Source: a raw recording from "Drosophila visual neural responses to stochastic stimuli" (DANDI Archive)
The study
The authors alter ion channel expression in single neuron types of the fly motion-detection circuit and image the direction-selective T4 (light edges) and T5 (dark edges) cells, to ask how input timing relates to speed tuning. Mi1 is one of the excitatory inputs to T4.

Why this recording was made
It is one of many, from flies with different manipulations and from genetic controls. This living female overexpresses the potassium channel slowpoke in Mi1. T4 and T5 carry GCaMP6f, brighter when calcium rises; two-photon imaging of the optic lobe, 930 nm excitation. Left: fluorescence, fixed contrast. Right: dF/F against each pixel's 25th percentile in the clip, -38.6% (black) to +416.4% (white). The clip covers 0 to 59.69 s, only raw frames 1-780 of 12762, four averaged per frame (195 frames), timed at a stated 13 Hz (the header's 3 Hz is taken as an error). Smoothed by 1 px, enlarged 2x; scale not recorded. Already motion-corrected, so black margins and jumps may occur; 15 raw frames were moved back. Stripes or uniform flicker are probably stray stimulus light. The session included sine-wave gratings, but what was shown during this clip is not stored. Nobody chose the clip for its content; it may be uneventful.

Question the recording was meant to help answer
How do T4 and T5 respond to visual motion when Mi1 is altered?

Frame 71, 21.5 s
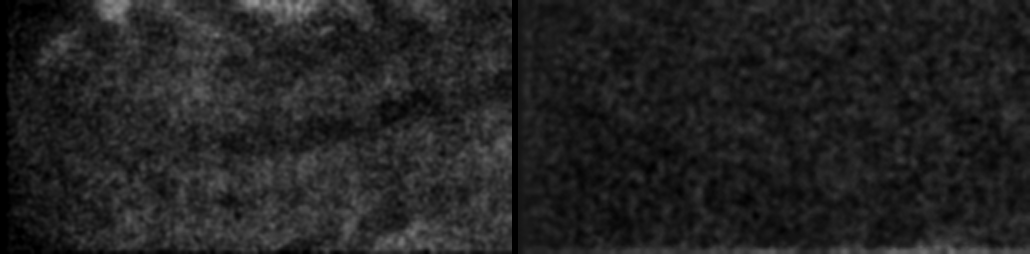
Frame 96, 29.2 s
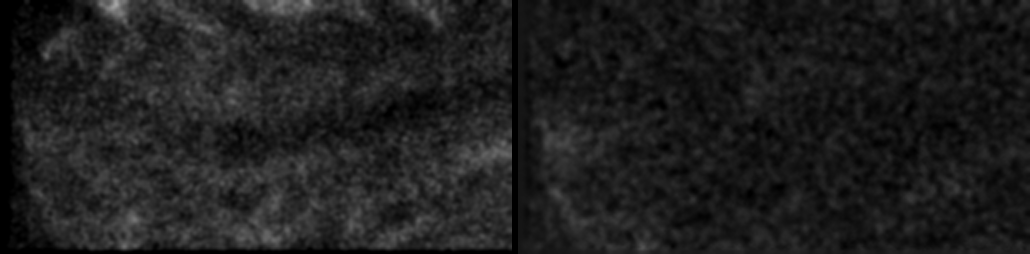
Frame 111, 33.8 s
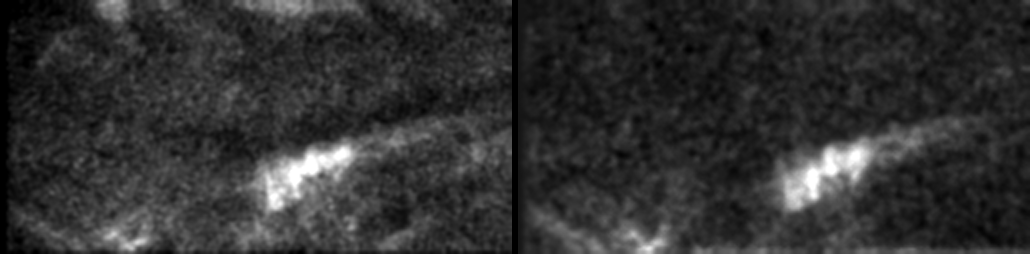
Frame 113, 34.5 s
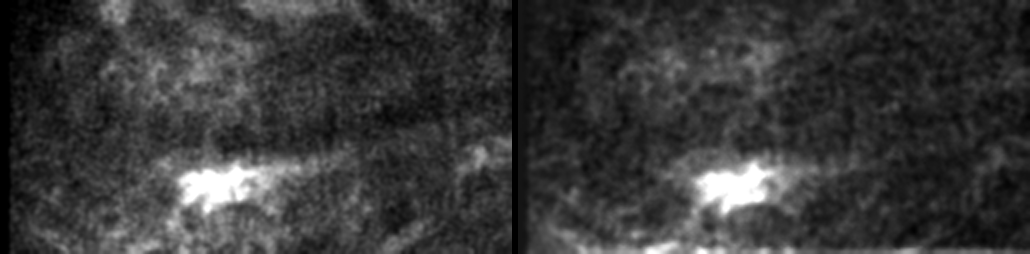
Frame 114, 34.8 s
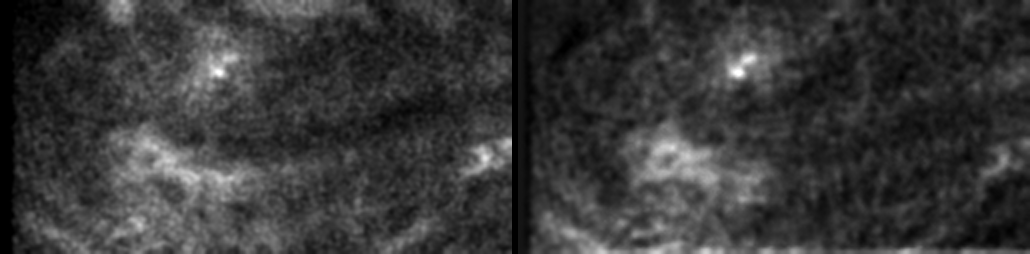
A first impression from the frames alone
Stationary after-responses depend on whether the sweep was first or second of its pair, not on its direction. Seen: after the first sweep in either direction, a branched mid-band group is active in place (16.6-18.5 and 37.8-41.2 s). After the second sweep in either direction, a site nearer the open end is active in place (27.1-28.0 and 48.9-51.1 s). Inference: whatever distinguishes first from second, perhaps edge polarity or the light level left on the screen, selects particular columns independently of motion direction. That could separate T4-like from T5-like responses even with one shared indicator. With only two pairs it may be coincidence.

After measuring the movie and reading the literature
Bright and dark screens favour different fly motion-cell clusters
After a moving edge has passed, fixed clusters of fly motion-detecting cells stay or become active, and which clusters do so follows whether the screen seems to have been left bright or dark rather than which way the edge moved, clearly in five of six flies and not convincingly in the sixth.

Three needed tests could not be run: no stimulus log, no way to separate T4 from T5, and only two cycles per fly. What follows is limited by that.

The observation is there. Two waves run one way and two the other. After the first of each pair a branched mid-field group lights up in place; after the second, a site nearer the open end. The mid group averages 32 and 24 grey levels in its two bouts and under 2 in the other site's; the open site averages 23 and 30, against 4.5 and 1.3. Whole-window maps, which need no chosen site, match by order (r 0.63, 0.66) and not by direction (0.00, -0.20). Starting later or removing the wave's own map keeps this, so it is not just the wave's tail, though the weak 27 s bout alone might be.

Two corrections. In the main fly the mid group also fires before the first wave reaches it, as light rises, so 'after-response' is too narrow. And part of the pattern is a sustained level, since even each window's floor shows it; isolated transients separate less well.

What distinguishes first from second is probably light: background steps up after first sweeps and down after second, clearly in four of six flies. A light edge then a dark edge is the simplest reading. Luminance itself, rather than sweep order, is favoured only by the early firing, seen in two of six flies.

The split repeats. Same-order maps win on average in six of six flies, but rec_15982486 does not stand out from shifted windows (rank 10 of 65), so I count five of six. Held-out regions agree in 45 of 48 comparisons; the failures are in rec_15982486 and rec_15983322. The control and both CT1 flies show it, so Mi1 slowpoke is not required.

Averaging, projection and excerpting: both panels agree in every fly, averaging blurs timing only, and black-margin frames were left out. Structured stray light is a smaller remaining risk; a short excerpt may overstate regularity.

Light/dark selectivity of T4 and T5 is ordinary (PMC5582866; PMC13211874). Left over is local, delayed activity on an apparently still screen. Its cause is untested: retinal saccades over still scenes drive motion cells (PMC10103069), and a hidden local stimulus is the main rival. I found no report of it, but the source paper could not be opened.

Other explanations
1. Structured stray light or another brightness-dependent background: for, background steps and the window floors carry the pattern (same-order highest in 6 of 6); against, it survives local high-pass, bouts rise and fall on a flat background, transient maps still favour same order in 6 of 6 (narrowly in 3: rec_15982486, rec_15983322, rec_15982388). About 8% as the whole cause.
2. Tail of the sweep's own calcium: for, the 27 s bout follows its wave by only 1-2 s, light is still falling then, and the open core is at 7.6 at 14-16.2 s; against, later windows and regressing out the sweep maps keep the split. About 5%.
3. Chance: for, two cycles per fly and variable delays (about 4.3 and 3.7 s for the mid group, 1.6 and 3.3 s for the open site); against, five other flies and the shift test. About 4%; cannot be excluded in rec_15982486.
4. Separate local or luminance-neutral stimulus in the gaps: untestable without the log; flat background argues only against a full-screen edge. About 15%. It overlaps with the explanation if tied to polarity.
5. Eye movement over a static scene: a possible cause, no eye trace. PMC10103069.
6. Mi1 slowpoke: against, the control and both CT1 flies show it; with one control, effect size was not compared. Under 3%.
7. Sweep order rather than luminance: confounded in the post-sweep windows; broken only by the early firing in 2 of 6 flies.

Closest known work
Nearest opened: PMC13211874 (passages): T4 responds to full-field light onset, T5 to offset, and ON/OFF moving edges identify single T4 and T5 terminals. Same: cells, polarity split. Different: flash-evoked, averaged over terminals.
PMC5582866 (passages): T4 ON-, T5 OFF-selective, local flicker responses; stimulus applied at the site.
PMC10103069 (passages): spontaneous retinal saccades over stationary scenes activate lobula plate motion cells; a candidate cause, different cells and method, no bright/dark split.
PMC8371135 (passages): Tm9 gives sustained luminance-linked OFF responses; a T5 input, full-field.
Left as new: local activity sorted by the light state of an apparently still screen. I did not find it in the passages read; the search was limited and the source paper closed.

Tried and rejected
Direction as selector: same-direction pairs are mostly near zero or negative; the exceptions are both in rec_15982486 (0.43 in a check, 0.23).
Genotype: rejected as a requirement.
Early firing as a general rule: rejected, 2 of 6 flies.
Open site active before the second sweep: a different place, overlap 9-12%.
Measurements against: single pairs where a cross pair beats same-order, such as rec_15983322 ON 0.33 against 0.36; its late-window ON pair is only 0.10, then 0.02.
Processing: averaging four raw frames blurs onsets to about 0.3 s and the 13 Hz rate is assumed, so delays are approximate; it cannot move activity between sites. The dF/F percentile and fixed contrast are constant in time; both panels agree in 6 of 6. Motion correction and blackened frames could matter near edges; such frames and borders were excluded. A 60 s excerpt of a far longer recording could make two cycles look like a rule.

